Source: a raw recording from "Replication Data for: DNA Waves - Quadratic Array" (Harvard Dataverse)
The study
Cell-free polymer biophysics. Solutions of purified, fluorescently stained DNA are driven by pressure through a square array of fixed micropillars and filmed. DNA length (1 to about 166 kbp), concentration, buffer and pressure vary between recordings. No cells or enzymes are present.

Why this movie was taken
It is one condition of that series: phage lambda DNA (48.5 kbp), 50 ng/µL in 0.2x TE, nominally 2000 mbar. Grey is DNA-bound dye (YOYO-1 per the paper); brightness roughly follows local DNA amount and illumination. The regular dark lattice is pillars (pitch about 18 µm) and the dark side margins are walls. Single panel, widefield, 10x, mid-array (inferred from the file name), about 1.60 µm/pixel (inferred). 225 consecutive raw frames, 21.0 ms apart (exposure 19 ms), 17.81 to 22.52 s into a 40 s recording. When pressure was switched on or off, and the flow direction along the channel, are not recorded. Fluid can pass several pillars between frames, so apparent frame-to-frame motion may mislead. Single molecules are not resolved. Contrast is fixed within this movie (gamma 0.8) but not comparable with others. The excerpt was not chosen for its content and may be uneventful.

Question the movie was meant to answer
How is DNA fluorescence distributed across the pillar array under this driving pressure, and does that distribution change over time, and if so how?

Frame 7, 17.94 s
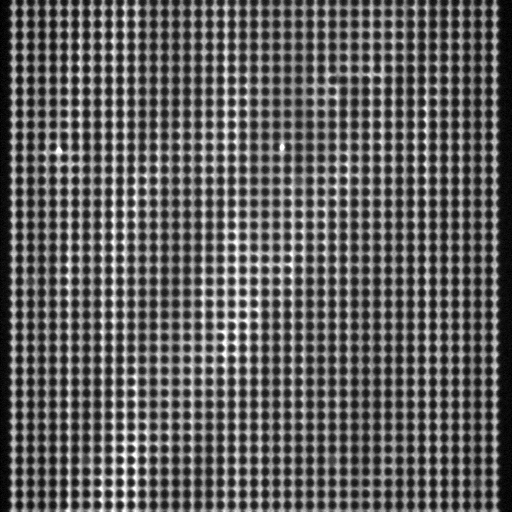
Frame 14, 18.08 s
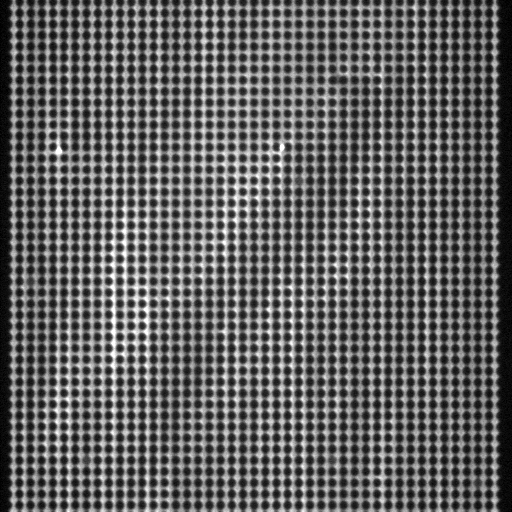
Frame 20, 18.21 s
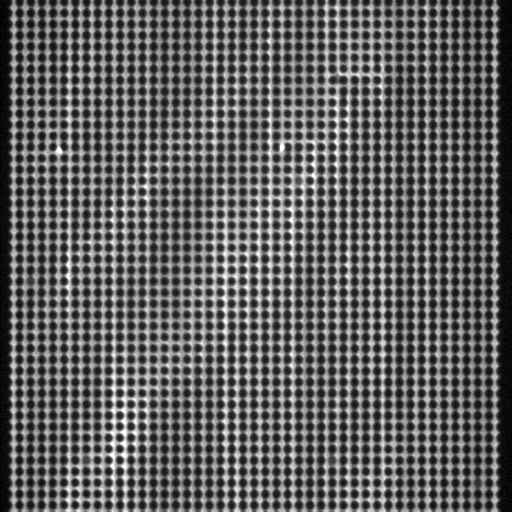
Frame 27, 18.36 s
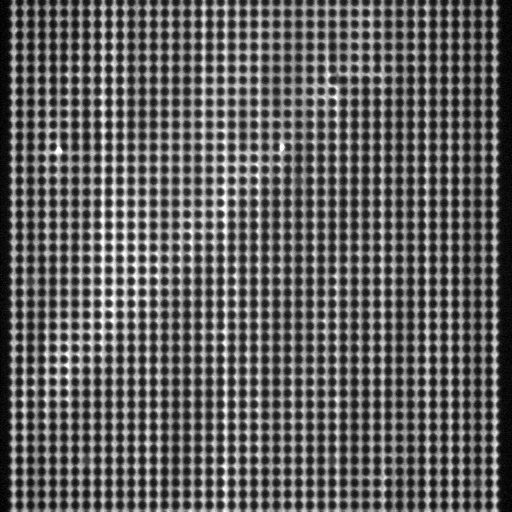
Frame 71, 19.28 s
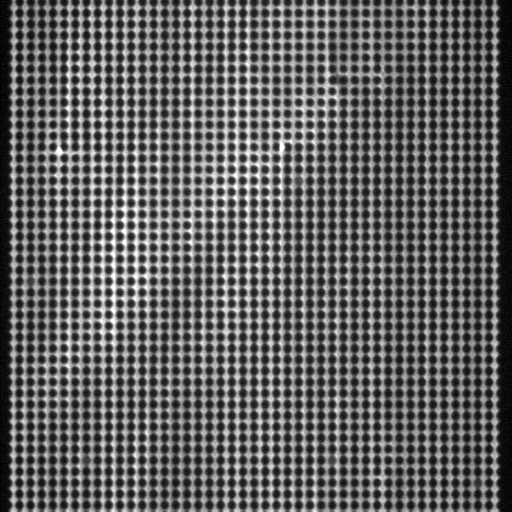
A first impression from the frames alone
Bands repeatedly split at the same DNA-poor lanes, leaving two lateral DNA-rich clusters. Seen: a DNA-poor strip recurs in nearly the same lanes near 18.21, 18.88, 19.01, 19.83, 20.08, 21.01, 21.97, 22.10 and 22.52 s. DNA-rich patches tend to lie on either side, with centres roughly 14 lanes apart, and a third DNA-rich region sometimes appears in lanes before the irregular pillar (21.17, 22.52 s). Continuous diagonals still cross the strip at other times. Inference: the wave may have a preferred lateral spacing as well as a spacing along lanes, or a hidden resistance difference may act as a fault between two weakly coupled lane groups. The notes mention lane slip and break-up but not a preferred break position.

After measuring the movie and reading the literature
The gap is a standing dim stripe
The lanes where the travelling DNA bands seem to split are a lengthwise stripe that is dimmer than both its neighbours in 97% of frames, and no extra splitting of the bands there was found beyond small, brief dips.

First, what could not be tested: there is no no-flow or dye-only reference, no second device and no view of the inlet, and the source paper could not be opened. Cause is therefore inferred.

Bright diagonal bands of DNA drift through the pillar array. The first reader saw them break repeatedly at the same few lanes, and proposed a preferred lateral spacing or a fault between two lane groups.

The dim lanes are real. Lanes 13-16 are darker than both neighbouring groups in 97% of 225 frames. But this is a standing condition, not a recurring event. The strip is about 10% dimmer in all five fifths of the movie, and by almost the same fraction at low, middle and high brightness. Picking a few still frames made it look like separate breaks.

Do the bands also break there more than elsewhere? The most sensitive test follows the strip's contrast with its flanks after the time average is removed. Real splits should make it vary more. It varies less than in most places: second lowest of 17 lane windows. Artificial splits 10% or more deep in a tenth or more of the time were detected; shallower and rarer ones would be missed. A mechanical fault should also decouple the two sides; lane-to-lane correlation stays high, and an injected fault drops it to -0.15. Two simpler counts of splits proved too insensitive to use.

Some measurements go the other way. At 8 of the 9 listed times the strip is dimmer than its own average, more than shifted times would give (0.9%), so small real dips do sit on the stripe. Correlation at zero delay over five lanes dips nearby, but not when the wave's tilt is allowed for. No preferred spacing of 14 lanes appears.

In the same field the stripe is present at 1500 mbar (0.87) and almost gone at 3000 mbar (0.98), while another dim lane keeps its depth in all three movies. This favours a shortage of DNA over fixed shading, but brightness is set per movie, and a constant ratio is also what shading would give, so optics may contribute.

The nearest paper opened, PMC10893274, notes lengthwise stripes in such arrays at lower velocity and attributes them most likely to inlet focusing and sample concentration fluctuations. What remains new is only that such a stripe can underlie waves and mimic splitting, in one field.

Verdict: dim lanes confirmed, repeated breaking not. The result is largely ordinary.

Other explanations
1. Static optics (illumination, depth, moire): would give a constant ratio in time, as seen. Against: the strip changes between movies while lane 27 does not; a broad Gaussian average gives the same strip. A partial contribution is not excluded. 0.2.
2. Preferred break position or fault between lane groups: predicts extra contrast variation or a lagged-correlation minimum. Neither is seen, and injected cases are detected, except shallow (5%) or rare splits. The 8 of 9 listed times below average speak for small extra dips. 0.07.
3. Preferred lateral wavelength of about 14 lanes: no positive autocorrelation peak to 21 lanes; an irregular spacing is not excluded. 0.05.
4. Wake of a trapped object: visible spots sit in lanes 4 and 24 and the strip spans the field, so the object would be outside the view. This is a variant of the best explanation. 0.1.

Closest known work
PMC10893274 (passages and all captions opened): same group, same kind of quadratic array (44 pillars across). Same: lengthwise stripes, attributed by the authors to inlet focusing and concentration fluctuations. Differs: 400 ug/mL DNA, 2x images, stripes mentioned at lower velocity; in the parts read, nothing says they persist under waves or mimic splits. Left as new: only that detail, in one field.
PMC10603618 (Methods and early Results opened): waves in triangular-pillar arrays; circular pillars give two mirrored orientations. No fixed splitting lanes in the parts read.
PMC9611613 (keyword passages opened): pulsing DNA streams and waves in displacement arrays; no fixed splitting lane in those passages.

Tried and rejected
Neighbour-lane correlation with free lag: no minimum at the strip. Zero-lag correlation over 5 lanes: local dip near lanes 11.5-12.5, removed by allowing lag. Minima count after removing the mean, and direct split count: both too insensitive to decide. Strip-contrast variation with injected splits: the most sensitive test, no excess. Lateral autocorrelation: no spacing. Affine brightness match between movies: inconclusive, because it also shifts fixed lane 27. Cell binning: excluded by a broad Gaussian. Repeated frames: none, consecutive frames differ by 8.0-9.1 grey levels; 0.1% saturated. The choice of 9 still frames from 225 helped create the impression of separate events.

